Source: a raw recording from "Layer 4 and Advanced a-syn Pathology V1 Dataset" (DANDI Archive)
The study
Alpha-synuclein preformed fibrils, which seed Lewy-like aggregates, were injected into mouse primary visual cortex (V1). Neuronal calcium was then imaged there in vivo, in layer 4 at 3-6 months and in another mouse line at a more advanced stage.

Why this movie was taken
It is one of many runs in the collection, a spontaneous activity run 5 months after injection in a live Scnn1a-Cre:GCaMP8s mouse. The file does not say whether this mouse received fibrils or was a control. Two-photon imaging shows GCaMP8s, targeted mainly to layer 4 excitatory neurons; it brightens when they fire and does not label aggregates. Left: fluorescence, fixed contrast. Right: same field, dF/F above each pixel's 30th percentile in this clip, 0% (black) to +116% (white); drops below baseline are not shown, fine speckle is noise and embossed edges are motion. Raw rate 10 Hz; four frames averaged, so 0.4 s per movie frame, 59.6 s in all, an excerpt (raw frames 785-1384 of 3000). Frames were rigidly aligned, resized and lightly smoothed; bleaching was not corrected. Spatial scale is not recorded; the view may be rotated or mirrored. It was not chosen for its content and may be uneventful.

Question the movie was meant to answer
Which cells in this V1 field change in calcium signal during a spontaneous run, when, and how are the changes distributed?

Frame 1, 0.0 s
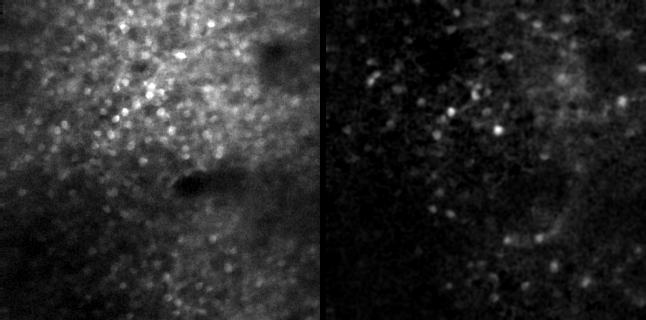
These are excitatory neurons of primary visual cortex in a living mouse, mostly layer 4 cells, which normally receive visual thalamic input, excite one another and pass activity to layer 2/3. When a neuron spikes, voltage-gated channels admit calcium; GCaMP8s binds it and brightens, then dims as pumps and buffers clear the calcium. In this spontaneous run, the activity reflects ongoing thalamic and recurrent drive and probably the animal's behavioural state. The study asks whether seeded alpha-synuclein pathology alters such firing, but this mouse's treatment is unknown and aggregates are unlabelled.

At the start, the network is sparsely active. Many small round somata carry resting indicator, most densely on one side of a dark elongated gap that is probably a blood vessel or its shadow, yet only a few dozen rise above their own baseline. Two somata stand out strongly, a short distance apart, while nearby neurons stay quiet, so activity is cell-specific rather than a field-wide burst. A faint strand near one of them may be a neurite. A weaker diffuse rise on the far side of the densely labelled region probably reflects neuropil, the pooled calcium of dendrites and axons, although slight focus drift could contribute. The cells may have fired before the clip began.

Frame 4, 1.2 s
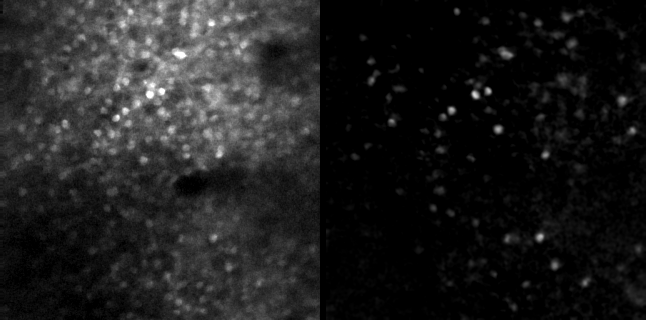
Several neurons fire within the same second, then the whole field dims, so this looks like a loose, brief co-activation rather than activity handed from cell to cell. Beside the dark gap, one neuron goes from modestly raised to bright by 0.4 s, peaks near 0.8 s and is already dimming at 1.2 s. This fits a brief burst of spikes, with calcium entering quickly and then being cleared. In the dense cluster, two neighbouring somata rise together and also peak near 0.8 s, as does a neuron across the gap. Common input or mutual excitation could align them, though one coincidence cannot show a connection. The strongly active cell below the pair fades gradually, as expected when firing slows.

The diffuse signal holds until about 0.8 s, then fluorescence falls by about 11% within 0.4 s over nearly the whole field, the dark gap included. Waning axonal and dendritic activity could do this, but so could a brightness or focus change, so part of the somatic dimming at 1.2 s is not cell-specific.

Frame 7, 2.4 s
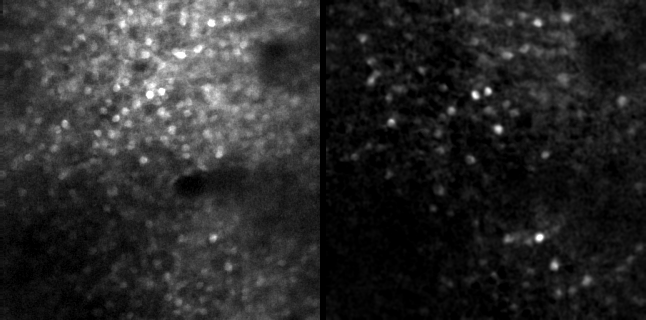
The same few neurons are being driven again while a weak shared drive returns, so activity is recurring in particular cells rather than moving on to a fresh set. The neighbouring pair in the dense cluster stays raised throughout and brightens further by 2.4 s. GCaMP8s decays quickly, so this probably needs continued or repeated spiking. The cell below them also brightens, so its earlier fading was only a lull. Across the dark gap, one neuron dips at 1.6 s, then climbs to its brightest of this interval by 2.4 s, consistent with a second burst. A faint streak beside it could be an in-plane dendrite or nearby neuropil.

Other cells go their own way: several fade, including two at the edge of the dense region, while a soma beside an already active one appears only at 2.4 s. Diffuse signal rises then across the dense region, probably from pooled axons and dendrites, though embossed texture suggests slight tissue motion contributes.

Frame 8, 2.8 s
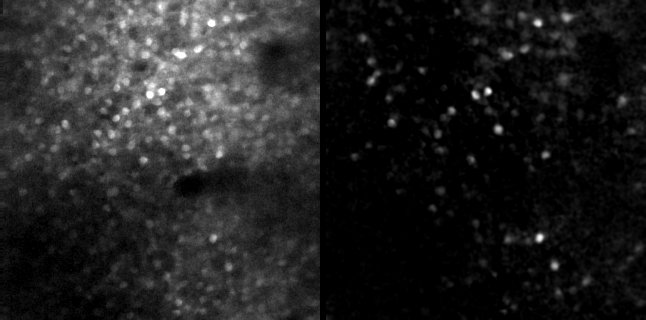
The same neurons stay active while the whole field dims. Fluorescence falls by about 8% within 0.4 s in quiet somata, in the surrounding neuropil and even over the dark gap, while the active somata lose about 4%. So general a drop could be waning neuropil or a small brightness or focus change, and on its own it does not show that pooled input and individual firing are separate. The fainter somata below the bright pair sink with it; much of their apparent rise at 2.4 s was therefore probably part of the same general change rather than their own spikes.

The pair stays bright, though its members begin to differ: one dims while its neighbour holds, which suggests related but not identical spike trains. The cell below them also dims, as if its firing is slowing and calcium is being cleared. Near the dark gap, a soma in the dense region holds or rises slightly against the falling background, so its signal is probably its own.

Across the gap, the bright neuron persists while the streak beside it fades, leaving open whether that was its dendrite or local neuropil.

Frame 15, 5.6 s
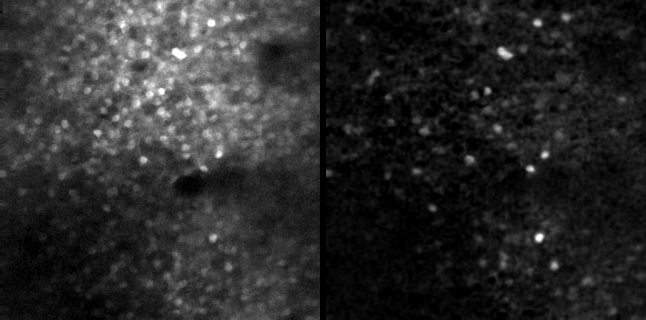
Activity is now shifting to different neurons as the earlier burst winds down. The bright pair fades, but unevenly: one member declines almost steadily from about 3.2 s, while its neighbour recovers at 4.8 s before dimming. Their inputs or spike trains therefore differ, weakening the earlier idea that they act as a tightly coupled unit.

Higher in the dense cluster, a two-lobed source, probably two touching somata, surges between 4.0 and 4.8 s and is still bright at 5.6 s. That fast rise and slow fall suggest a strong burst, perhaps with further spikes while calcium is cleared. Beside the dark gap, a previously quiet neuron appears at 5.2 s and brightens by 5.6 s alongside a nearby cell, which could reflect shared input. Across the gap, the persistent neuron dips at 4.8 s, when the whole field dims a little, then climbs well above its earlier level by 5.6 s, as if driven again.

The diffuse signal nearly vanishes at 3.2 s because fluorescence drops by 11-13% at once in active somata, quiet somata and neuropil alike; it returns as broadly at 5.2 s. Such even steps do not mark a change in particular neurons, and could come from widespread neuropil, a focus shift or a brightness change.

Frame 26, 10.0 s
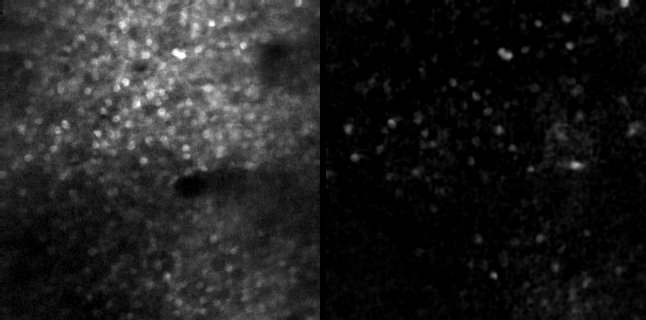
The network keeps handing activity from one small set of neurons to another, while the cells from the last set fall silent at their own rates. Beside the dark gap, one of the two recently active cells loses most of its signal by 7.2 s while its neighbour fades more slowly; across the gap, the persistent neuron declines from about 7.2 s and is weak by 10.0 s. Their firing has probably slowed, letting calcium clear.

The two-lobed source stays bright through 9.2 s, too long for one brief burst with GCaMP8s, so repeated spiking is likely. Its lobes change unequally, supporting two touching somata.

New neurons join at scattered sites: one at the field's edge from 7.2 s, one near the second dark patch by 8.0 s, and one far across the gap at 9.2 s. By 10.0 s the wider diffuse signal has dropped, yet an elongated source appears beside the gap within a faint local haze, perhaps a neurite and its neuropil, though brief tissue motion could stretch a soma.

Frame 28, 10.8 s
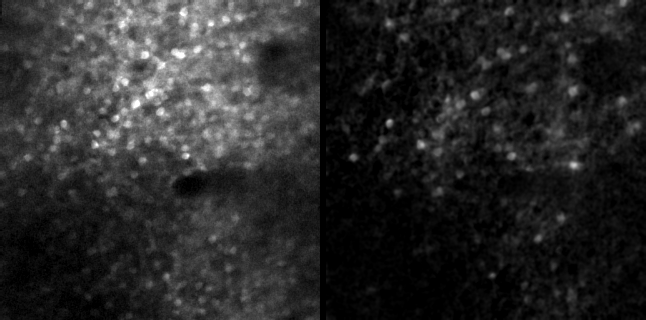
The network moves from a quiet lull to a broad rise within about 0.4 s. At 10.4 s only scattered neurons remain raised; by 10.8 s fluorescence is up by about 14% over the field, most in the dense region, and several somata there rise well beyond that, including a loose row through the cluster, one beside the dark gap and one below the second dark patch. The near-simultaneous onset fits a common thalamic or recurrent volley reaching many dendrites but making only some cells fire strongly. Dark, soma-sized holes within the haze could be neurons that did not join. However, the outlines of resting cells also change here, so a shift of the imaging plane could account for part of this rise and the apparent recruitment.

The two-lobed source has already dimmed by 10.4 s, before the shared rise, and regains little at 10.8 s, so its firing probably slowed on its own. The far neuron across the gap is weak by 10.4 s and stays weak, more like ordinary calcium clearance. Beside the gap, the elongated source brightens further; a thin strand leading from it at 10.4 s strengthens the case for a soma with an in-plane neurite.

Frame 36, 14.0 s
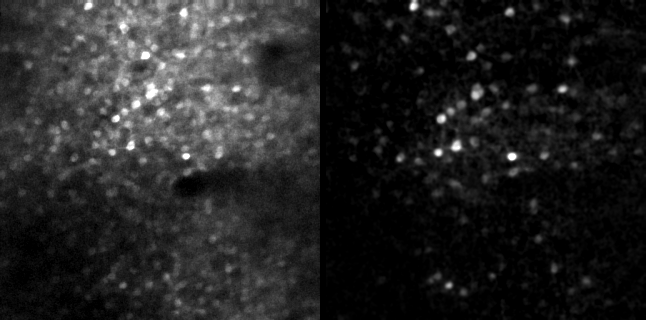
The shared rise grows into a broad, brief recruitment of the dense region, then resolves into sustained firing by a few neurons. Strongly raised somata there increase from one at 10.4 s to nearly thirty at 11.6 s and fall to fewer than ten by 12.4 s, while almost none join across the gap. This fits a regional volley, although the resting outlines that changed at 10.8 s have not returned, so a lasting plane shift probably adds to it. By 11.2 s, three sites surge almost together: an elongated source in the cluster's row, a soma lower in the cluster and one beside the dark gap. The latter two stay bright through 14.0 s as the diffuse signal wanes, so repeated spiking probably maintains their calcium. A strand above the lower soma shows at 11.2 s but is largely gone by 12.0 s, perhaps a briefly active dendrite or local neuropil.

The row source dims and changes shape by 13.6 s, suggesting that adjoining cells contribute unequally. Other neurons join later: one at the field's edge by 12.8 s, one below the second dark patch by 13.2 s, a small group far across the gap by 13.6 s, and another low in the cluster by 14.0 s. These staggered onsets against a falling background favour cell-specific firing over one continuing global event.

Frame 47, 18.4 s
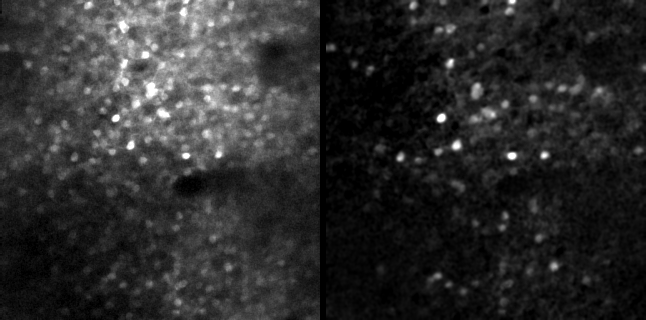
A small core of neurons keeps firing for seconds while others drop in and out around it, so activity is persistent in a few cells rather than spreading. In the cluster, the soma at the lower end of the row, already active, surges at about 14.4 s and stays very bright, probably through repeated spiking. Fine strands surround it only during that surge, perhaps dendrites or local neuropil sharing the strong calcium entry. Of the two bright somata low in the cluster, the one active since 11.2 s fades from about 16.0 s, while the neighbour that joined at 14.0 s stays bright, so closeness does not ensure shared firing. In mid-cluster, another soma joins at 15.6 s and holds.

Beside the dark gap, one neuron dips around 16.0 s and is driven again by 16.8 s, while its neighbour is raised by 14.4 s, weakens slightly around 17.6 s and recovers. Below the second dark patch, three somata are active together by 16.0 s, then wane, consistent with brief common input. Across the gap, two cells brighten briefly around 17 s.

At 18.4 s a soma high in the cluster appears as diffuse signal rises; mesh-like texture makes a focus shift a possible contributor.

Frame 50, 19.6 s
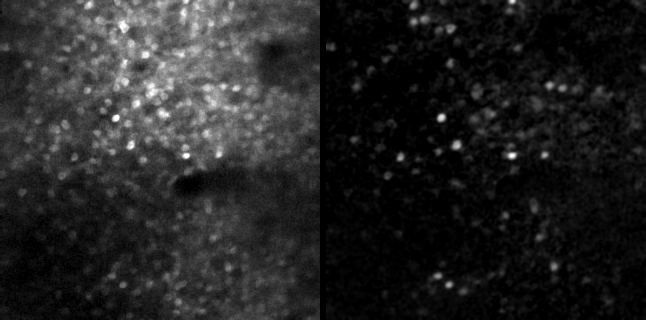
Weaker cells fade as the whole field dims by roughly 8% from 18.4 s, while the core neurons, starting from much higher calcium, remain clear. In mid-cluster, a group of touching somata and the row source dim mostly by 19.2 s, and the soma high in the cluster, which stood out at 18.4 s, declines steadily, as after a short burst. The bright cell at the row's lower end, the lower soma and one neuron beside the gap weaken only modestly and still stand out at 19.6 s, so they are probably still spiking.

Far across the gap, two neighbouring somata strengthen from 19.2 s as the diffuse signal falls, which favours their own firing, perhaps from common input.

Several faint ring-shaped somata also emerge in and below the cluster by 19.6 s. GCaMP is usually kept out of the nucleus, so rings suggest the focal plane now cuts different cells through their middles. A small focus shift therefore probably explains part of both the dimming and these apparent recruits.

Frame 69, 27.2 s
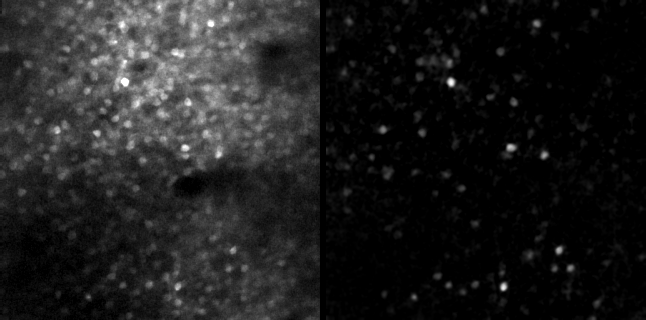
The network replaces its active set, and neurons across the gap are recruited together for the first time. In the cluster, the soma at the row's lower end fades sharply by 20.8 s and the lower soma by 22.0 s, so their sustained spiking has probably stopped. Higher in the cluster, a soma modestly raised at 22.0 s climbs to intense signal by 24.8 s and stays bright, suggesting repeated firing; the soma above it brightens only briefly around 26.0 s.

Beside the dark gap, two touching somata swap roles: the active one dims as its partner appears at 22.0-23.2 s, and the partner dominates by 27.2 s. Their nearby companion dips from 23.2 s and is driven again by 24.8 s.

Across the gap, strongly raised somata increase from three at 22.0 s to eight at 22.8 s, before the cluster shows a similar rise, and diffuse signal there swells too. This fits a regional volley. Most of its members fade within a second or two, but one surges at 23.2 s before weakening, adjacent cells join by 24.0-24.8 s, and a separate soma becomes intense at 25.2 s and stays bright. These signals outlast the streaky rise at 20.8 s, probably motion, so local firing best explains them.

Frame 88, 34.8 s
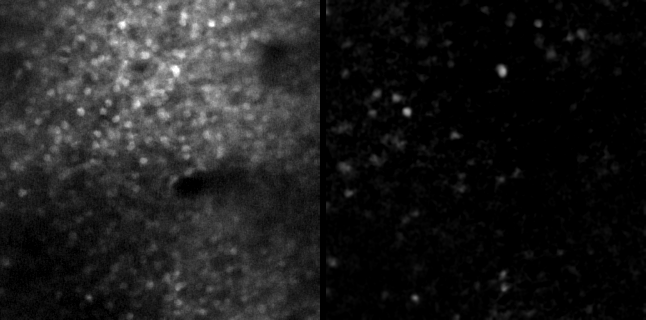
The network hands over again: activity across the gap dies down and firing moves to neurons in the dense cluster. The intense cluster soma holds through 28.4 s, then drops sharply by 29.6 s and is gone by 32.4 s, as expected when sustained spiking stops and calcium is cleared. The neurons beside the gap also fade to near baseline by 31.2 s. Across the gap, most active cells weaken by 28.4 s, though one briefly outlasts its neighbours. The near-common loss there by 29.6 s suggests waning shared drive, but softer cell outlines make a focus shift a possible contributor.

A haze confined mainly to the cluster appears at 29.6 s, and by 31.2 s several somata there are bright, including a broad source that is probably two touching cells. This fits a local volley. That source fades from 32.4 s while an adjacent soma appears and strengthens through 34.8 s, so neighbours fire in sequence. Elsewhere in the cluster, another soma rises modestly at 33.6 s and strongly by 34.8 s, with little surrounding haze, favouring its own burst.

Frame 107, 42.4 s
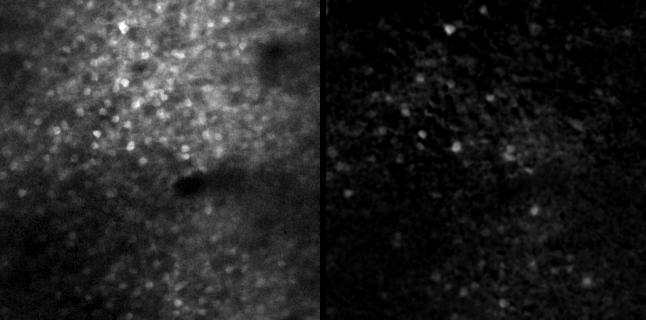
The network makes another gradual handover: two strongly firing cluster neurons wind down as other cells take over. Both strengthen by 36.0 s and stay intense at 37.2 s, which suggests repeated spiking, while two neurons near the second dark patch are active with them by 38.0 s. The cluster pair dims from about 37.6 s, but by 42.4 s one is nearly gone while the other keeps a weak signal, so any common drive does not impose identical firing. A neuron at the cluster's outer edge surges by 38.4 s, then fades. Across the gap, another is active from about 37.2 s before clearing its calcium.

At 38.4 s the diffuse signal almost disappears, but active somata lose at least as large a share of their fluorescence as the field's 8%. They persist because their calcium rise was large, which does not separate their firing from pooled input. The field brightens by about 13% at 39.6 s, and in the same step a lower cluster soma jumps from baseline to bright; it dips, then recovers by 42.4 s, probably through renewed spiking. A soma high in the cluster brightens sharply at 42.4 s, and a neighbouring pair beside the gap rises within local haze, perhaps from shared input. Embossed texture in the cluster means tissue motion may exaggerate this last recruitment.

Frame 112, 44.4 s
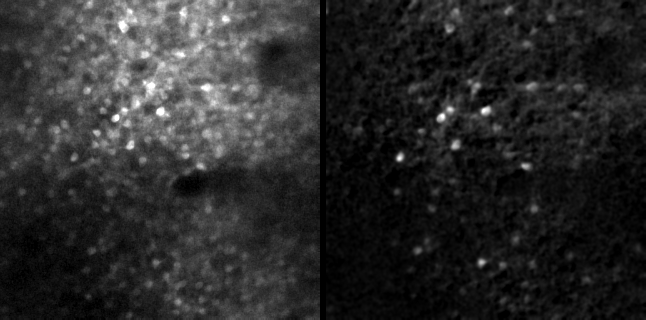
A new set of cluster neurons is recruited within about 0.8 s, just after the whole field dims and recovers. The soma high in the cluster dims from 42.8 s, and the pair beside the gap fades with its haze, so their firing probably slows. Right at the gap's edge, a neuron already faintly raised surges at 43.2 s and then dims slowly, which fits a strong burst followed by calcium clearance. At 43.6 s fluorescence falls by 12-13% in most cells and over the gap alike, so this moment is not good evidence for a pause in firing.

At 44.0 s two adjacent cluster somata, a third nearby and one at the cluster's outer edge rise together, and by 44.4 s they stand about 70-100% above rest, far more than the field's 17% rebound; the lower soma, which had faded, is driven again. This near-common onset fits a shared thalamic or recurrent volley. Embossed texture at 44.4 s suggests motion adds to it, especially in a straight row of weaker somata, but the earlier onset favours real firing. Across the gap, one neuron fires from 43.2 s and wanes as another strengthens by 44.4 s, so timing there differs.

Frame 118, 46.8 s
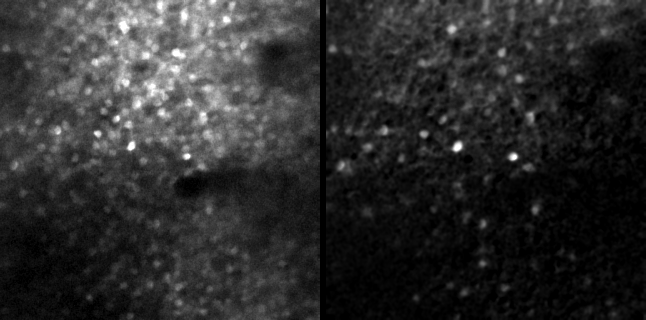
The volley's recruits wind down at different rates while one cell is driven harder, so a shared start does not fix how long each cell fires. One of the two adjacent cluster somata, its partner and the outer-edge soma fade from 44.4 s, the third nearby soma only from about 45.2 s; all are weak or much reduced by 46.8 s, as expected when spiking slows and calcium is cleared. The lower soma dips around 45.6 s, then climbs from 46.0 s to intense signal, probably through a renewed burst.

Other cells join in sequence: a soma high in the cluster flares at 45.2 s and declines, one near the lower soma holds from 45.6 s, and the two-lobed source seen early in the clip peaks again at 46.4 s. At the gap's edge, the neuron that fired through 11-22 s reappears at 46.4 s and is intense by 46.8 s. Across the gap, one neuron strengthens by 45.2 s, then both wane.

Diffuse signal stays up across the cluster from 45.2 s and is strongest at 46.8 s, but not across the gap. Its mesh-like texture leaves neuropil activity and tissue motion mixed.

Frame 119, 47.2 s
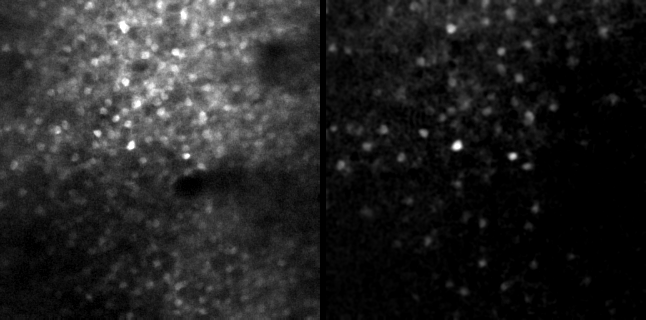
The strongly driven neurons stay bright as the field dims, but they dim with it. Fluorescence falls by 7-8% within 0.4 s, and active somata, quiet somata and the neuropil between them lose nearly the same share. That is too even to be clearance in individual cells; tissue settling after motion, a brightness change or waning of widespread neuropil could each produce it. It therefore cannot show whether these neurons fire independently of shared input.

The lower cluster soma stays intense, which fits continued spiking. The neuron at the gap's edge loses about a quarter of its 46.8 s rise, more than the general dimming would suggest for its neighbours, perhaps as spiking eases, while its weaker companion holds and now looks more compact. Of two somata near the lower one, the closer to the cluster's interior fades markedly and the other only modestly, so neighbours still differ in timing.

A few faint somata, including one on the cluster's flank, become clearer against the darker background. Their rises are small, so weak firing and a slight focus change cannot yet be separated.

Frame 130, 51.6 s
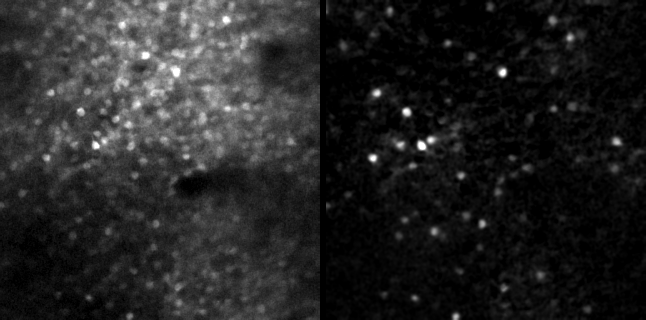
Firing returns to neurons that were active around 35-38 s, and they join in stages rather than in one volley. The lower soma dims gradually from 47.6 s and is weak by 50.4 s; the neuron at the gap's edge stays bright until about 48.8 s, then fades too, so both bursts have probably ended and calcium is being cleared.

A neuron on the cluster's outer flank rises by 48.0 s, peaks around 49.2 s and then declines. The soma high in the cluster that was intense at 37 s is bright again by 49.2 s, intense by 50.0 s and stays so, suggesting repeated spiking; its former partner and a neuron near the second dark patch come back with it. Three close somata low in the cluster are moderately raised by 50.0 s, but only the middle one surges strongly at 51.2 s, with others nearby also brightening. A recurring ensemble with shared input could explain this. The outlines of resting cells also resemble those of 35-38 s again, so a returning imaging plane could help bring the same cells back into view.

Fluorescence falls widely at 50.4-50.8 s, which exaggerates the later rebound. The middle soma still far exceeds its 50.0 s level, favouring a real burst.

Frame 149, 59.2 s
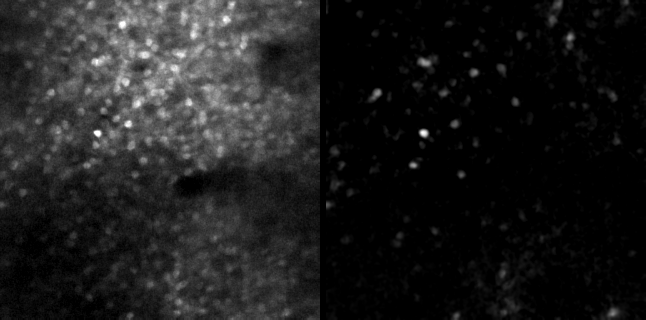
The network sustains firing in several cells, broadens, then quiets before other neurons take over. Low in the cluster, the middle soma stays intense through 55.2 s, so its surge was sustained firing, probably repeated spiking; its flanking cells fade sooner. Higher up, two touching somata rise from 52.8 s, and one dominates by 54.4 s and outlasts most others. A short row of somata on the cluster's far flank appears together by 54.0 s, perhaps through shared input, while a neuron across the gap strengthens too. Around 54 s about two dozen somata, on both sides of the gap, are strongly raised at once.

By 56.8 s most of these cells dim and the diffuse signal vanishes over much of the field. Waning drive and calcium clearance fit, but so broad a loss could include a focus or brightness shift. Haze returns over the cluster but not across the gap at 57.2 s, and is largely gone by 58.0 s. A soma beside the former middle cell emerges at 58.0 s, peaks at 58.8 s and is still bright at 59.2 s as that cell is nearly lost; another high in the cluster peaks with it. Changed cell outlines make a focus shift possible, but this isolated, strong rise favours a burst of its own.

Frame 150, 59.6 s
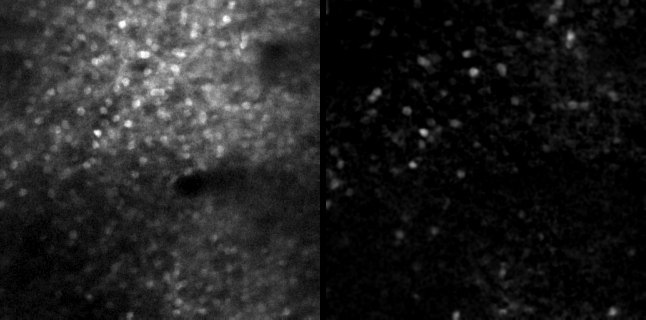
The clip ends mid-handover. The neuron that took over just before 59.2 s is dimming, as if its burst is ending and calcium is being cleared, while other cluster neurons are recruited. Higher in the cluster, a moderately active soma brightens further, and a neighbour barely raised before appears beside it, perhaps through shared local input. On the cluster's outer side, another soma also emerges, while two already active cells nearby fade.

Weak diffuse signal rises over most of the field, by about 6%, and most clearly on the flank nearer the second dark patch; it rises slightly across the gap too, so this step gives little evidence that the regions differ. A short row of somata within the returning haze brightens together, but it looks smeared along one direction and several cell outlines shift, so tissue motion probably contributes.

Over this minute, scattered neurons fired in overlapping bouts, with occasional shared rises on one side of the gap and some cells returning later. That alone cannot show whether alpha-synuclein pathology is present.

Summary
Layer 4 excitatory neurons spike on thalamic and recurrent input; calcium enters, GCaMP8s brightens, then dims as calcium is cleared. Over this minute, small, scattered sets of neurons were active in overlapping bouts while most cells stayed near baseline. At 0 s two somata dominated; a two-lobed source, probably two touching cells, was active from about 4.8 to 9.6 s. At 10.8-12 s nearly thirty cells of the dense cluster rose together, and a small core then stayed bright to about 20 s, long enough to suggest repeated spiking. Neurons across the gap were recruited together at 22.8-23.2 s. Activity there waned by 29.6 s, and cluster cells took over by 34.8 s. A near-common onset at 44.0-44.4 s broke up as each cell faded or was driven again. From about 49 s the cells of 35-38 s returned, within broad activity peaking near 54 s; a broad quiet at 56.8 s and new recruits followed. Background fluorescence repeatedly stepped up or down by roughly 8-17% over nearly the whole field.

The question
Partly answered. Individual neurons clearly change, in bouts that last a median of 2 s, with about one in eight lasting 5 s or more. About three-quarters of the strongly active cells lie in the dense cluster and along the gap's edge; expression and focus also differ there, so this need not mean unequal firing. Active sets differ over time, but some cells return. Shared rises at 10.8-12, 22.8-23.2 and 44.0-44.4 s suggest occasional regional drive. Two limits apply. Field-wide steps change active and quiet cells by nearly the same share. The outlines of resting cells also drift together on both sides of the gap, which points to slow movement of the imaging plane. Spike counts, behavioural state and any effect of pathology cannot be read here.

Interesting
First, six cells bright at 35.6-38.4 s are all bright again at 49.2-54.8 s. Cortical ensembles do recur in visual cortex [PMC8376248], so this could be one. Confidence is low to moderate, because the resting outlines also return then and a returning plane could reveal the same cells. Repeat the analysis over the full run with depth tracked, then stimulate one member optogenetically.

Second, some neurons hold high calcium for five seconds or more (about 14-20 s). This could be repeated spiking, slow clearance in a stressed cell, or a bright cell drifting into the plane. I am fairly sure of the duration, unsure of the cause. Targeted electrical recording during imaging would separate them; comparing bout lengths between fibril and control mice, with aggregates stained afterwards, would test a link to pathology.

Third, the sudden collapses of diffuse signal (3.2, 38.4, 47.2 s) do not show that shared input and local firing are separable, because active somata usually dim by a similar share. Similar steps occur in another run of this mouse and in another mouse, so they are not specific to this recording. They could be state-linked neuropil, or axial motion, which can distort apparent links between calcium and behaviour [PMC7318612]. A calcium-insensitive reference dye, with pupil and running records, would tell them apart.

